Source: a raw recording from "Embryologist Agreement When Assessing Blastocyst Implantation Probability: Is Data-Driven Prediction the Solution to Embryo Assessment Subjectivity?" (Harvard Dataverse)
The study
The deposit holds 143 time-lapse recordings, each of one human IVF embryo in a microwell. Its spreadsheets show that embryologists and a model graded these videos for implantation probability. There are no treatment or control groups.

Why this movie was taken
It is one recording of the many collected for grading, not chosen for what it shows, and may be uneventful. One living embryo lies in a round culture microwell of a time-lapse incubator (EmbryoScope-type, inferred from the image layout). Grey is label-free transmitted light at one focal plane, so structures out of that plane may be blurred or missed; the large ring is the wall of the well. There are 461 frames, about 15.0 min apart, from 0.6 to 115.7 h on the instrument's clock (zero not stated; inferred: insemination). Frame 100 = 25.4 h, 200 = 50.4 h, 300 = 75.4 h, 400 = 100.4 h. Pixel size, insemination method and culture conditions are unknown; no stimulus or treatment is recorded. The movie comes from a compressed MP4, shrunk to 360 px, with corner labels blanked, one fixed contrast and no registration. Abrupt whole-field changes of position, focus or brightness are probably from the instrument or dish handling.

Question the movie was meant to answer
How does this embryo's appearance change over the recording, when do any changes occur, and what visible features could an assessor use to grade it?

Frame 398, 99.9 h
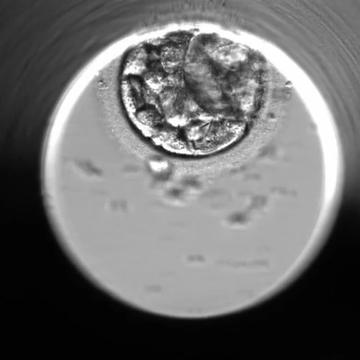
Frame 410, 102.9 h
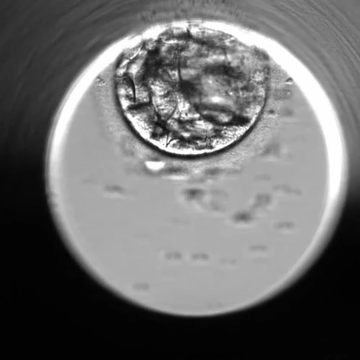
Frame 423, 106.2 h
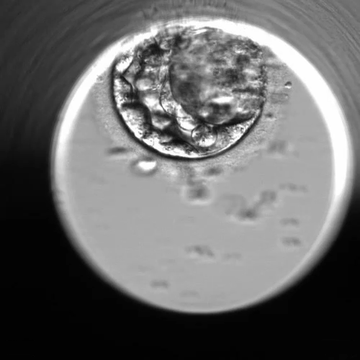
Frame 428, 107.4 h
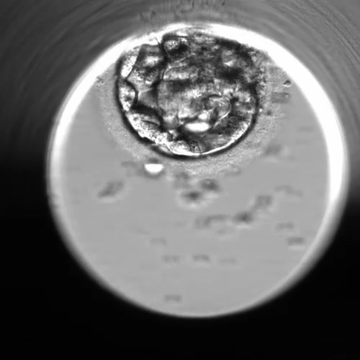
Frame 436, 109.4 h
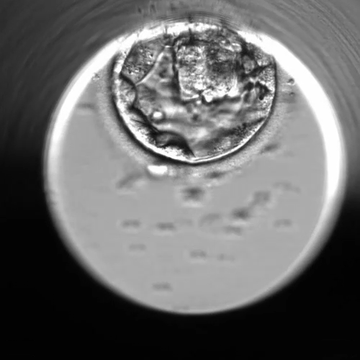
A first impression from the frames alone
A subdivided blastocyst becomes single-chambered through a partial collapse. Seen: from about 98 to 106.7 h a large domain with a smooth curved edge sits beside several small clear spaces. It caves in within one or two intervals (106.7-107.2 h). One wide cavity is present by 108.7-108.9 h and the inner cells form a discrete ball by 110.7-111.2 h. Known: in mouse, small fluid pockets coarsen into one blastocoel. Inference: rupture of a partition or tethers, rather than gradual coarsening, may have completed cavity merging here and released the inner cells to round up. Collapse is usually read as purely adverse, so a remodelling role would be worth testing. One embryo and one plane cannot show cause.

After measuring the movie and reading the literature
Brief early-blastocyst collapse precedes one cavity
In one five-day-old human embryo that looked divided into one large and several small fluid spaces, a brief shrinkage at about 107 hours was followed within two hours by a single cavity and a compact clump of inner cells, but the sequence was not seen in either of two comparison embryos and nothing shows that the shrinkage caused the change.

First, what could not be tested. Proving that collapse merged the cavities needs other focal planes, time-matched embryos with and without contraction, and a fluid or membrane marker. None was available. The two informative comparison movies repeat the full sequence 0 of 2 times.

What is seen is one event in one embryo. At about 107 h it was an early blastocyst with a large, smooth, outwardly bulging domain at upper right and a crescent of cells and small clear spaces along the left and lower rim. Between frames 425 and 427 the domain's edge broke up and vanished. Embryo width fell from 154.7 to 140.0 px by frame 428 and was back at 154.4 by frame 433; a second alignment gave a similar loss. The loss looks to be on the domain's side, but that depends on alignment. Texture in the former domain then doubled, while zona and background did not. On refilling, fluid opened to the left and below, and a discrete cell mass stood at upper right by about 108.5 h, later rounding.

The best reading is a weak spontaneous contraction. A quarter of the volume may have been lost if shrinkage was even, and some fluid probably left the embryo; both are inferred.

The causal step is not shown. No rupture is visible, lower-left clearing is uneven, and a residual partition lasts to about frame 438. An earlier, tentative dip at frames 418-419 merged nothing. VVEG_1267 contracted but kept a separate pocket, and its inner mass became compact hours later. GLPD_224 reached one cavity without contraction; its later collapse made it look more subdivided, though its inner cells never formed a tight mass.

The single plane matters. It could make one continuous cavity look divided, and an inner mass rolling into focus could seem to appear. Rim similarity was lowest at frame 426, so some movement there is not excluded. Compression or the 15 min spacing would not produce a shrinkage followed by regrowth over several frames.

The source record concerns grading and mentions none of this; the paper was not reachable. The nearest paper opened, PMC11247853, reports first collapses before full blastocyst formation at 106.6 +/- 8.2 h lasting 0.9 h, with euploidy no lower than in non-collapsing embryos (53.2% versus 50.0%). The timing is thus ordinary, and early collapse is not read as purely adverse. A helpful role for weak contraction has already been suggested. What is left as new is a single coincidence between such a collapse, loss of subdivision and a compact inner mass.

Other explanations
(1) Cavities were already continuous out of plane, and the septum was the inner cell layer or a fold (about 45%, compatible with the main explanation). For: one plane, mottled out-of-focus material over the domain, pockets at different depths. Against: smooth convex edge lasting hours. Not excluded; the deciding test, other focal planes, is unavailable.
(2) Ordinary merging that would have happened anyway, coincident with the contraction (about 45%). For: GLPD_224 merges without contraction; left spaces already enlarging at 412-418. Against: the domain edge had persisted for hours, then vanished in two intervals.
(3) Contraction triggered merging by rupturing a partition or tethers (about 15%). For: timing; fluid opening on the opposite side on refilling. Against: no rupture seen, gradual clearing, residual partition to frame 438, 0 of 2 repeats.
(4) Focus, rolling or handling artefact as the whole account (about 5%). Against: zona and background sharpness steady, outline shrinks then regrows. A local roll of the inner mass into the focal plane remains possible and would by itself make the mass seem to appear; rim similarity dipped at 426.
These overlap, so the figures are not exclusive.

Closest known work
Nearest, PMC11247853 (opened, passages): 3288 human blastocysts; first collapse before full blastocyst formation starts at 106.6 +/- 8.2 h, shrinks the measured cavity area by 23.9%, lasts 0.9 h; euploidy 53.2% for those that collapse only then versus 50.0% with none, though blastulation is prolonged. Same: stage, hour, duration, modest size. Differs: no cavity number or inner-mass architecture in the passages read; its percentage uses cavity area, mine outer outline. Left as new: only the coincidence, in one embryo, of such a collapse with loss of subdivision and emergence of a discrete inner mass.
PMC10546075 (opened, passages): meta-analysis linking collapse to fewer euploid embryos and pregnancies, but citing a possible benefit of weak (<20% volume) contraction for hatching and calling for study of its role in blastulation. Differs: no cavity merging.
PMC6993166 (opened, passages): contracted embryos had lower euploidy and implantation; outcome study.
PMC8445475 (opened, passages): theory of cavity coarsening; coalescence said to be observable late in mouse blastocoel formation. Differs: no contraction-triggered merging.
PMC9366165 and PMC10366360 (opened, passages): strings between inner mass and trophectoderm; both cite Ebner 2020 (not opened) associating strings with collapse.

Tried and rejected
First outline tracing jumped to inner edges in several frames; replaced by time-constrained traces. Alignment to the well slipped by about 7 px at frame 426, so frames were realigned to the zona bead; its centroid also jitters by several px, therefore only left-plus-right width is relied on. The a check trace fails after about frame 440 (177.7 px at 441, 165.0 at 442) as the zona thins; not used. Kymographs and frame differences carry the alignment slip. Texture windows are crude: in VVEG_1267 the score hardly changes at its visible contraction (12.7 to 13.4, then 16.2), so texture fails as a collapse detector there and that comparison rests on inspection. VVEG_1267 and GLPD_224 outlines were not traced. Whole-embryo rotation is judged unlikely from recognisable rim cells, not measured to be absent. Not possible here: other focal planes, the remaining recordings of the deposit, fluid tracer or membrane imaging.

